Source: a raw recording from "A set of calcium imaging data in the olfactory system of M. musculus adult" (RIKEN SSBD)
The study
In vivo two-photon GCaMP imaging of the adult mouse olfactory system, from sensory neurons in the nose to mitral/tufted cells in the olfactory bulb. The recordings compare activity during nasal airflow (natural breathing, artificial sniffing or continuous flow) and during odors at several dilutions.

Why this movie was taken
It is one of a series with benzaldehyde, here 1:1000 with periodic airflow, one artificial sniff per 0.6 s; a companion recording uses continuous airflow. The signal is GCaMP (variant not recorded) in mitral/tufted cells, probably dendrites in glomeruli. Odor, dilution, airflow and cell type are inferred from labels or signals. Both panels show the same 509 x 24 µm strip. Top: gray fluorescence. Bottom: dF/F against the mean of 41-46 s, blurred by 4 µm; black no change, red +30%, yellow +80%, white +150% or more, blue -25%, cyan -50%. Detector offset is not subtracted; motion and bleaching are not corrected. The 188 frames, 0.106 s apart, each average 3 scans and cover 41.0-60.8 s of a 315 s recording. Stimulus times are not recorded; the first of six odor presentations is inferred to start at about 48 s. The recording was not chosen for its content and may be uneventful.

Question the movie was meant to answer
Does fluorescence along the strip change with the sniff cycle or around the inferred odor onset, and if so where, when and in which direction?

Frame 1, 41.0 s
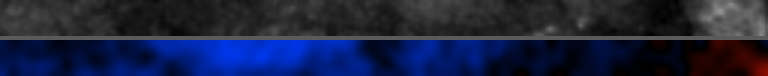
The strip probably crosses several glomeruli of the olfactory bulb, where sensory axons carrying the same odorant receptor release glutamate onto the apical tufts of mitral and tufted cells. Depolarization and spikes open calcium channels in those tufts, and GCaMP brightens as it binds the calcium. Periglomerular and short-axon cells restrain both the axon terminals and the tufts, so activity can fall as well as rise. In other work, many sensory neurons respond to the pressure of airflow as well as to odor, so clean air alone can drive the bulb at each sniff. Here one artificial sniff every 0.6 s supplies that rhythm, and benzaldehyde, inferred to arrive near 48 s, tests what odor adds to it.

The system is now in its pre-odor state, and calcium is already uneven. A broad stretch of neuropil lies up to roughly a quarter below its own 41–46 s mean, while the brightest patch, at one end and probably a separate glomerulus, sits slightly above its mean. Because that mean spans about eight sniffs, the low stretch may be tufts caught between sniff-driven calcium rises, with the end patch at another phase. Slow drift or tissue movement could look the same in a single frame; repetition at 0.6 s would favor sniff coupling.

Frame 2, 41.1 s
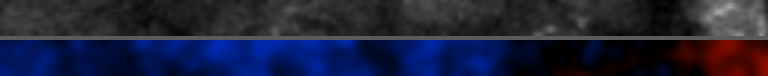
Calcium probably edges up in two separate parts of the strip, as if a sniff's sensory input were beginning to reach the tufts. The neuropil that was lowest recovers part of its deficit but stays below its mean, while the bright end patch climbs further above its own. The tissue between them changes little, and some of it remains low, so this is not a uniform brightening of the strip.

GCaMP can start to brighten within a tenth of a second when dendritic calcium channels open, so the speed suits synaptic drive. Because both regions move upward, the opposite signs seen at first need not mean opposite phases; the end patch may simply lead, or start from a higher level. Inhibition lifting from the low tufts would look similar here. One step is close to frame-to-frame flicker, and slight tissue movement could contribute, so sniff coupling is still unproven.

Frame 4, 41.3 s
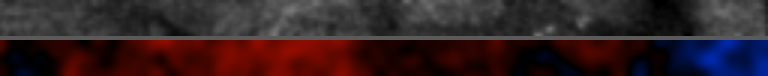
Calcium now rises quickly across the broad neuropil while it falls in the end patch, as expected if sniff-driven input reaches these glomeruli at different phases. The central part of the low stretch flips first, from about 11% below its mean to about 12% above it within a tenth of a second. Its outer part and the neighboring neuropil follow about one frame later, both only slightly above their means. A stagger like this could reflect differences in receptor sensitivity or in local inhibition.

The end patch drops from above its mean to below it over the same two steps, so the joint rise described at 41.1 s was brief, and the patch either leads the others or runs opposite to them. Lateral inhibition could help lower it, but so could decay after an earlier input. The small bright spots stay in place, arguing against a large sideways shift; axial movement could still contribute to so fast a fall. This precedes the inferred odor, so airflow is the likelier drive.

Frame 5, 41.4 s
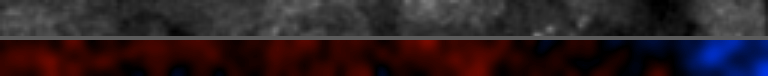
Calcium is already falling in the central neuropil that rose first, while tufts on either side are still gaining. The middle of the broad stretch drops from about 13% above its mean to 5% above it. The outer end of the strip and the neighboring neuropil toward the end patch both climb to about 8% above theirs. This outward order extends the stagger seen at 41.3 s and would suit glomeruli driven at slightly different times within one sniff, with periglomerular inhibition perhaps helping to cut the early response short.

The central fall is not too quick for GCaMP. Zero here is the mean over several sniffs, not a resting level, and the tufts have lost only about a quarter of the 30-point rise from their last trough. Falling calcium or renewed inhibition could each produce it, and small axial movement could add to it. The end patch stays about 11% below its mean, so its dip outlasts one frame; whether that is inhibition, decay or movement remains open.

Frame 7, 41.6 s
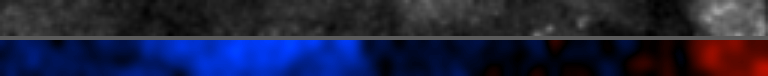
Calcium is now back near its 41.0 s pattern, about 0.6 s later, as expected if the tufts have completed one cycle of the artificial sniff. In the central neuropil, the fall noted at 41.4 s continues over two more steps to about 19% below its mean. That makes single-frame noise an unlikely cause of the fall: channels have probably closed, and calcium is being pumped out and buffered, perhaps helped by periglomerular inhibition. The outer end follows more weakly. The neighboring neuropil settles just below its mean, with a fairly sharp border that suggests a separate glomerulus.

The end patch instead climbs from about 11% below its mean, through the mean, to about 14% above it. Its near-opposite timing favors sniff input at another phase, or release from inhibition, over decay or bleaching. One cycle cannot exclude axial movement paced by airflow, since tissue at different depths could brighten and dim oppositely.

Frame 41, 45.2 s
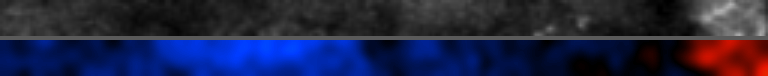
The tufts keep following the artificial sniff without visible adaptation: six sniffs later, calcium has returned to almost the same pattern, with the central neuropil again about 19% below its mean and the end patch about 18% above its own. The slightly stronger end patch is within what sampling phase or flicker could produce, so I see no lasting gain, bleaching or odor effect.

The latest sniff repeats the earlier sequence. Central calcium climbs from trough to about 16% above its mean within 0.2 s, the outer end peaks about 0.1 s later, and the end patch is lowest with that outer peak. Central calcium then falls back over about 0.3 s. The neighboring neuropil is less regular: its sniff peaks range from about 3% above its mean to 17% at 43.9 s, so its input or excitability varies from sniff to sniff even before odor.

This repetition makes airflow-paced input at different phases the likelier explanation, with inhibition possibly shaping it. Fine texture in the central neuropil and end patch brightens and fades with the sniff, as individual dendrites would, while the small bright spots hold their contrast to about 1%. That argues against movement of the whole field, although local airflow-locked axial movement remains possible.

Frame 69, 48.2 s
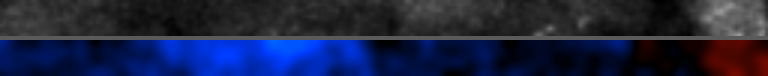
Airflow still paces the tufts, and the neuropil between the center and the small bright spots shows its strongest sniff responses so far, but this is probably its own variability rather than odor. It jumps from about its mean to 22% above it within 0.1 s at 47.9 s, stays near 24% for one more frame and falls slightly below its mean by 48.2 s. The sniff before did almost the same, reaching 21% at 47.4 s, ahead of the inferred onset, and the region had reached 17% at 43.9 s. The central neuropil still peaks near 14% before its usual trough.

The sharp borders suggest a single glomerulus whose sensory axons or tufts respond unevenly from one sniff to the next. An early trace of benzaldehyde could add to the drive, but a return below the mean within 0.3 s gives no sign of sustained input. The stable bright spots argue against a large sideways shift, while small axial movement remains possible.

The end patch now rises only about 9% above its mean. It was similarly weak at 47.6–47.7 s, before the neighbor's latest rise, so that rise's lateral inhibition cannot explain the earlier weakness.

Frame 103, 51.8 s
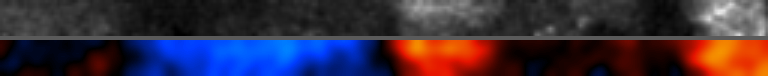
The bulb has just been through a strip-wide surge, about a second after the inferred odor onset, and is now in a changed state. At 49.0 s, within one frame, calcium jumps in the central tufts (about +62%), in the neuropil around the small bright spots (over +100%) and at the outer end (about +50%). The last two pass +150% a frame or so later. The neuropil between the center and the bright spots follows about 0.2 s after the first regions and also passes +150%, and the end patch rises from 49.3 s. So fast and broad a rise fits benzaldehyde driving many glomeruli with different latencies.

The regions then part ways. The center and the bright-spot neuropil peak again with the next sniff, at 49.7 s. The center falls below its mean by 50.1 s, to about −27%, and its sniff swing almost vanishes near 51 s before returning at a depressed level, about −24% to −9%. The bright-spot neuropil and the outer end are near baseline by about 50.5 and 51.5 s. The end patch keeps rising with each sniff, to about +42% to +69%. The neuropil between the center and the bright spots decays but still holds about +26% to +57%.

Central depression right after strong excitation suggests inhibition by periglomerular and short-axon cells; sensory adaptation or lost airflow drive could look similar. An axial shift would not readily give this sequence.

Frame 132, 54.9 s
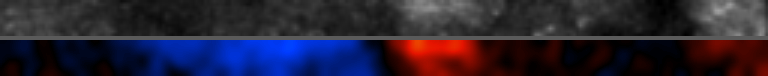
The bulb is returning to its airflow rhythm, but one glomerulus-like region still carries extra calcium about six seconds after the surge began. The neuropil between the center and the bright spots has slipped from about +40% to +25% averaged over a sniff. It now moves between roughly +17% and +37%, with its brightest part near 60% at 54.7 s. Continued benzaldehyde input or slow odor clearance could sustain this; without stimulus times, I cannot separate them.

The central tufts regain a fuller sniff response, reaching their mean again at 52.7 s and then swinging from about −19% to +6%, so their suppression has eased. The end patch loses its elevation over the same second and again cycles from about −15% to +16%, opposite to the center. Receptor adaptation, falling odor or weaker inhibition could explain this. The outer end sits near its mean with little of its earlier sniff rhythm, perhaps because its sensory axons are adapted.

The active neighbor falls while the center recovers, so its inhibition may have contributed. Yet it is still well above its mean when the center resumes its swings, so inhibition from that neighbor alone is unlikely to have set the center's level. The center and end patch reversing together could also reflect an axial shift relaxing, but that would less readily explain the neighbor's persistence.

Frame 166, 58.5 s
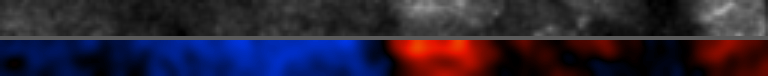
The odor-associated response is fading slowly, and the glomerulus-like region between the center and the bright spots still holds extra calcium about ten seconds after the inferred onset. Averaged over each sniff it has changed little, from roughly +30% to +23%. Its dips have deepened from about +17% to +10%, while its peaks still reach about +35%, near 60% in the brightest part at 57.7 s. Falling benzaldehyde, receptor adaptation or reduced glutamate release could explain the decline. Its persistence over many sniffs fits lingering input better than slow GCaMP decay alone.

The central tufts still swing from about −20% to +5%, short of their pre-odor peak near +16%, so weak inhibition or reduced airflow drive may remain. The end patch keeps its opposite swing of about ±15%.

The active region no longer follows the sniff closely. Its rises come at uneven intervals; in the latest sniff it rises once with the center and again with the end patch. Uneven sensory input or activity generated within the glomerulus could do this. Movement paced by airflow would be expected to keep a steadier rhythm.

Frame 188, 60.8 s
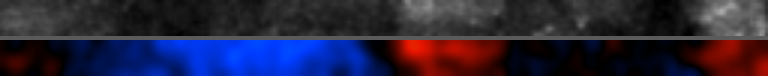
The bulb is still airflow-paced, while the extra calcium in the glomerulus-like region wanes and rebounds about 12 seconds after the surge began. That region falls from about +38% at 58.6 s to only 4–9% above its mean between 59.4 and 59.9 s, then returns to +29% at 60.2 s and +32% at 60.6 s. A rebound like this fits fluctuating sensory input or excitability better than smooth odor clearance or GCaMP decay.

The central tufts jump to about +7% at 60.4 s and return to about −21% by 60.8 s. The outer end peaks about 0.2 s after them but only weakly, with roughly a third of its pre-odor sniff swing. The end patch swings oppositely, from about −13% to +13%.

The active region is now lowest while the center peaks, then rebounds as the center falls. The double rise at 58.5 s therefore does not recur here, which supports a loosened tie to the sniff rather than a fixed second input. Across the movie, the sniff rhythm predates the inferred odor. The surge follows it, and a sustained rise outlasts the surge in one region.

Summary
Sensory axons drive mitral and tufted cell tufts in glomeruli, local interneurons restrain both, and GCaMP reports the resulting calcium. From 41.0 s, artificial sniffs probably pace these tufts. Central neuropil swings from about −19% to +16% every 0.60 s, the outer end lags it by about 0.1 s, and the end patch runs nearly opposite. In a companion recording of closely matching tissue under continuous airflow, this rhythm is absent. In other work, about half of glomeruli show airflow-driven axon responses [PMC13116878].

The main event is a strip-wide surge at 49.0 s. Center, outer end and the neuropil around the bright spots rise within one frame. The region between the center and the bright spots follows by about 0.2 s, and the end patch rises from 49.3 s. All but the center and end patch pass +150%, where the display clips. The center peaks on two sniffs near +65%, then falls to −27% and loses most of its rhythm until about 51.5 s. The end patch gives enlarged sniff responses, up to +69%, until about 52.5 s. The outer end is back to its mean by 51.5 s. Only the region between the center and the bright spots stays raised, near +25% on average from 53 s, with a brief fall to 4–9% near 59.7 s.

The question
Yes, for both. Fluorescence follows the sniff cycle in the center, outer end and end patch, and less regularly between the center and the bright spots. About a second after the inferred onset, nearly the whole strip brightens; the center then darkens for about 2.5 s, and one region stays bright to the end. The same regions surge in much the same order in the companion recording, so odor is the likely cause. Brief rises at 47.4 and 47.9 s were probably ordinary variation. Stimulus times are unrecorded and only one presentation is shown. The bright spots hold their position and contrast, which argues against whole-field movement, but local airflow-locked movement is not excluded.

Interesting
1. The active region turns a transient into a plateau that loosens from the sniff: about two thirds of its pre-odor fluctuation is sniff-locked, but only a fifth after 52.6 s. It also fluctuates without sniffs in the companion recording, so intrinsic or irregular sensory input is plausible. Imaging axon terminals alongside tufts would separate these.

2. The center is excited for two sniffs and then suppressed below its usual trough. It also dips, by about 12%, after odor under continuous airflow, so lost sniff drive alone cannot explain it. Inhibition from other glomeruli, which in other work grows with overall excitation [PMC11908152], or sensory adaptation could. Blocking local GABA receptors would test this.

3. The center and end patch keep nearly opposite sniff phases before and after the surge, but the outer end keeps only about a third of its sniff swing. Lasting adaptation of its axons is one guess. Changing the sniff rate and imaging a calcium-insensitive reference dye would distinguish circuit timing from movement.

